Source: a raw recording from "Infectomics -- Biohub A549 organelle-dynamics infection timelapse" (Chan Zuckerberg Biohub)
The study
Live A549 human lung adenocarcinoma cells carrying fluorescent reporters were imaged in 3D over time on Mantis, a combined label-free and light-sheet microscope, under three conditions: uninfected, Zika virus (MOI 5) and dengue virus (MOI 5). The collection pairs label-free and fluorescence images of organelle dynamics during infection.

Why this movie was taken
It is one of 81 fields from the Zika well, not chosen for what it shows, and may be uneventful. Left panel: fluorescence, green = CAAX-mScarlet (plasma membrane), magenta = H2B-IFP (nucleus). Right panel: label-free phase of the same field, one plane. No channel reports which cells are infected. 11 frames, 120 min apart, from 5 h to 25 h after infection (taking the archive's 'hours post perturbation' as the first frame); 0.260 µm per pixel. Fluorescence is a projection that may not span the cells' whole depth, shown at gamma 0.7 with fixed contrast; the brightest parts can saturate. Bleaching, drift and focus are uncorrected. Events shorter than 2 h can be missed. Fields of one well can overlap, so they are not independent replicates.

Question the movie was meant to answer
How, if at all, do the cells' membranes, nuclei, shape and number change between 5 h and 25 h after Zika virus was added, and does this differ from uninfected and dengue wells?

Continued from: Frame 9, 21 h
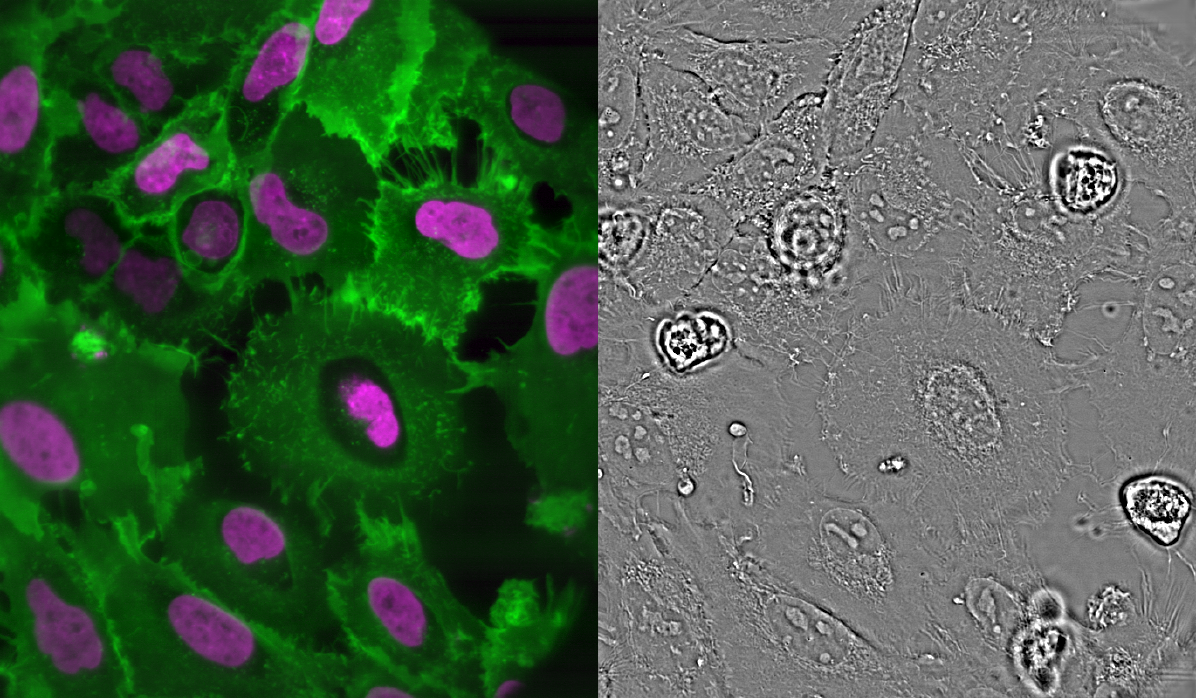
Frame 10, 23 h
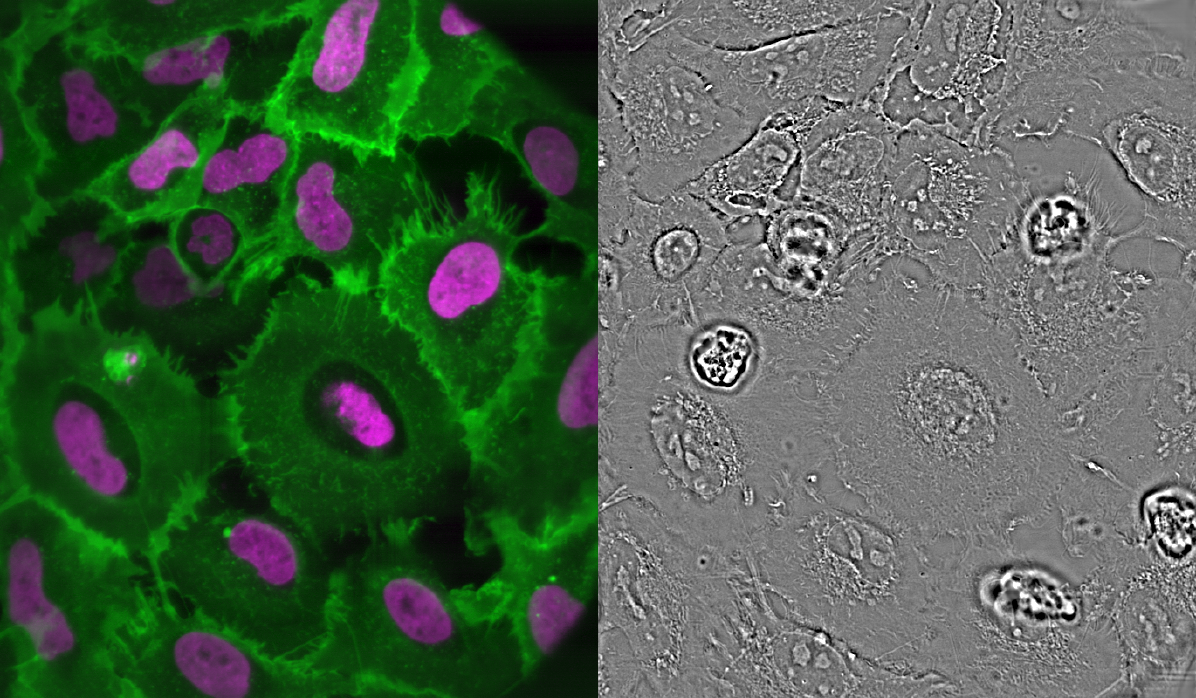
The central cell neither divides nor dies over this interval. Its frayed chromatin has persisted for two hours, with no further loss of total H2B, in a flat, well-spread body, which argues against mitosis or rapid apoptosis. H2B fills only part of the CAAX-poor oval, which phase shows crowded with granules. This cell has had a CAAX-poor oval since 5 h, so the new feature is the displaced nucleus, not the oval. Part of the nucleus may lie outside the imaged slab, or the envelope may be weakened or pressed by internal membranes. The cell to its lower left now has a narrower H2B profile beside a similar CAAX-poor crescent. In other work, Zika replication vesicles gather on one side of the nucleus in most infected A549 cells by 24 h (PMC13288479). That fits, but no ER or viral marker tests it, and an uninfected cell at this hour also has a soft-edged notch facing a CAAX-poor, puncta-filled zone.

The long-rounded cell's nucleus again looks smaller and notched, with less total H2B, so depth shifts cloud its apparent recovery. The outer daughter of the dim pair shows an irregular nucleus and a small, halo-edged body in phase, perhaps rounding. The contracting cell to the right has crawled about 14 µm downward, leaving retraction fibres and a wider gap. Apoptotic bodies persist, but I see no new blebbing collapse, and many neighbours retain nucleoli.

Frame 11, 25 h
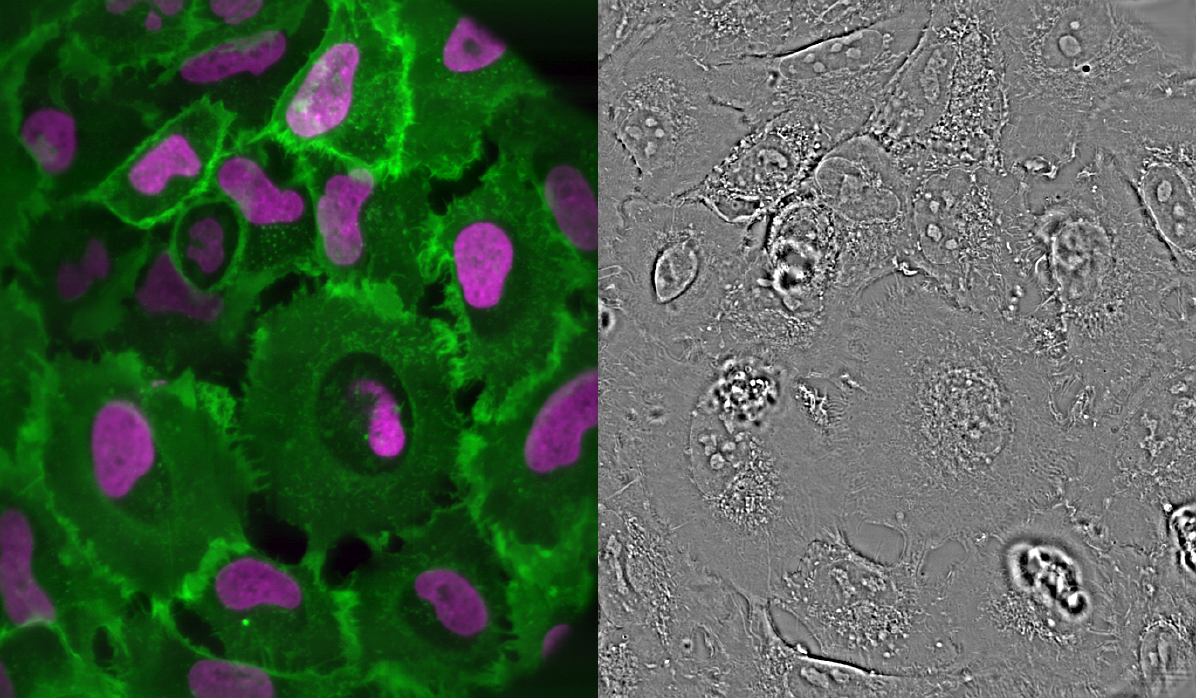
The central cell keeps losing visible chromatin while it stays flat and spread. H2B is now a narrow comma with a faint, frayed tail inside the CAAX-poor oval, with less than half the signal it had at 19 h although most neighbours have kept theirs, and phase shows granules but no clear nucleoli. Four hours without rounding or blebbing makes mitosis or rapid apoptosis unlikely. Falling total signal means the chromatin has not simply moved sideways: part has probably left the imaged slab, or the envelope has ruptured. A perinuclear organelle mass, such as Zika's clustered replication membranes, could be displacing the nucleus, but nothing here identifies it. The lower-left neighbour's crescent has largely closed around a fuller nucleus, so that distortion was reversible.

The contracted cell at right has respread, replacing retraction fibres with a broad lamella over most of the gap, so its contraction was migratory. The left apoptotic body has slumped into loose granules beside a neighbour's nucleus, with only faint H2B specks left, fitting breakdown; other refractile remnants overlie living cells. The long-rounded cell persists with its dim, notched nucleus.

By 25 h, deaths coexist with many spread cells retaining nucleoli. Three uninfected fields show no comparable collapsed cells at this time, whereas a second Zika field does, so the deaths are probably associated with infection, although no marker shows which cells were infected.

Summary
A549 cells maintain their sheet by adhering, crawling, dividing and spreading over gaps. From 5 to 9 h, traction rearranged the cells, while most nuclei stayed smooth with clear nucleoli. One cell showed prophase-like chromatin at 11 h and had become two daughters joined by a probable midbody bridge at 13 h. They were re-entering interphase at 15 h, when another division probably finished lower down; two more probably finished between 19 and 21 h.

Death became evident late. One flat cell contracted and blebbed at 17 h, and another had collapsed with fragmented chromatin at 19 h, both fitting apoptosis, with further blebbed bodies at the field edges. Neighbours spread over vacated ground. From 21 to 25 h, the large central cell lost more than half its visible H2B from one side of its nucleus while staying flat. A long-rounded cell persisted throughout. Many other cells remained spread with nucleoli at 25 h, so decline was patchy.

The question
Membranes ruffled and retracted throughout (5–25 h), largely as ordinary migration, with apoptotic-looking collapse added from 17–19 h. Most nuclei stayed intact, but one became markedly eccentric and frayed (21–25 h). Division continued to 21 h. Visible nuclei rose from about 15 to 21; two uninfected fields rose similarly and one fell slightly, so number does not separate the wells, and cells crossing the edges prevent a measure of net growth. H2B dimming occurred in every well and is not an infection sign.

Collapse does differ. From 17 to 25 h, three uninfected fields showed no blebbed, collapsed cell, although one held a persistent refractile vesicle cluster beside an intact nucleus. A second Zika field showed several collapses over 19–25 h, and the sparse dengue field showed two at 15–17 h. Light damage alone is therefore less likely, and a virus-associated effect not unique to Zika more likely. Attribution stays tentative: there is one well per condition and no infection marker, and in other work Zika-infected A549 cells at lower MOI died mostly after 24 h (PMC6912272).

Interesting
The central cell's chromatin is lost from view within a CAAX-poor oval that this same cell has carried since 5 h, and an uninfected cell also has a soft nuclear notch facing such a zone, so the zone is not itself viral. Granules crowded over the nucleus fit clustered replication membranes, which Zika forms on one side of A549 nuclei by 24 h (PMC13288479), but displacement out of the slab or envelope rupture fit too; confidence is low. Full-depth stacks with lamin, ER and Zika NS3 or dsRNA staining would separate them.

The rounded cell survives 20 h, a secure observation. Its nucleus appears to empty and refill, but its total H2B rises and falls with its area, so movement in depth may explain much of this. It may be stressed, poorly attached or enclosed by a neighbour (entosis). Resliced stacks, LAMP1 staining and ROCK inhibition could test enclosure.

The left apoptotic remnant ends as loose granules against a healthy neighbour's nucleus at 25 h. The neighbour may be engulfing it, or the debris may simply lie on top; confidence is low. A pH-sensitive dye on dying cells and annexin V blockade would test uptake.

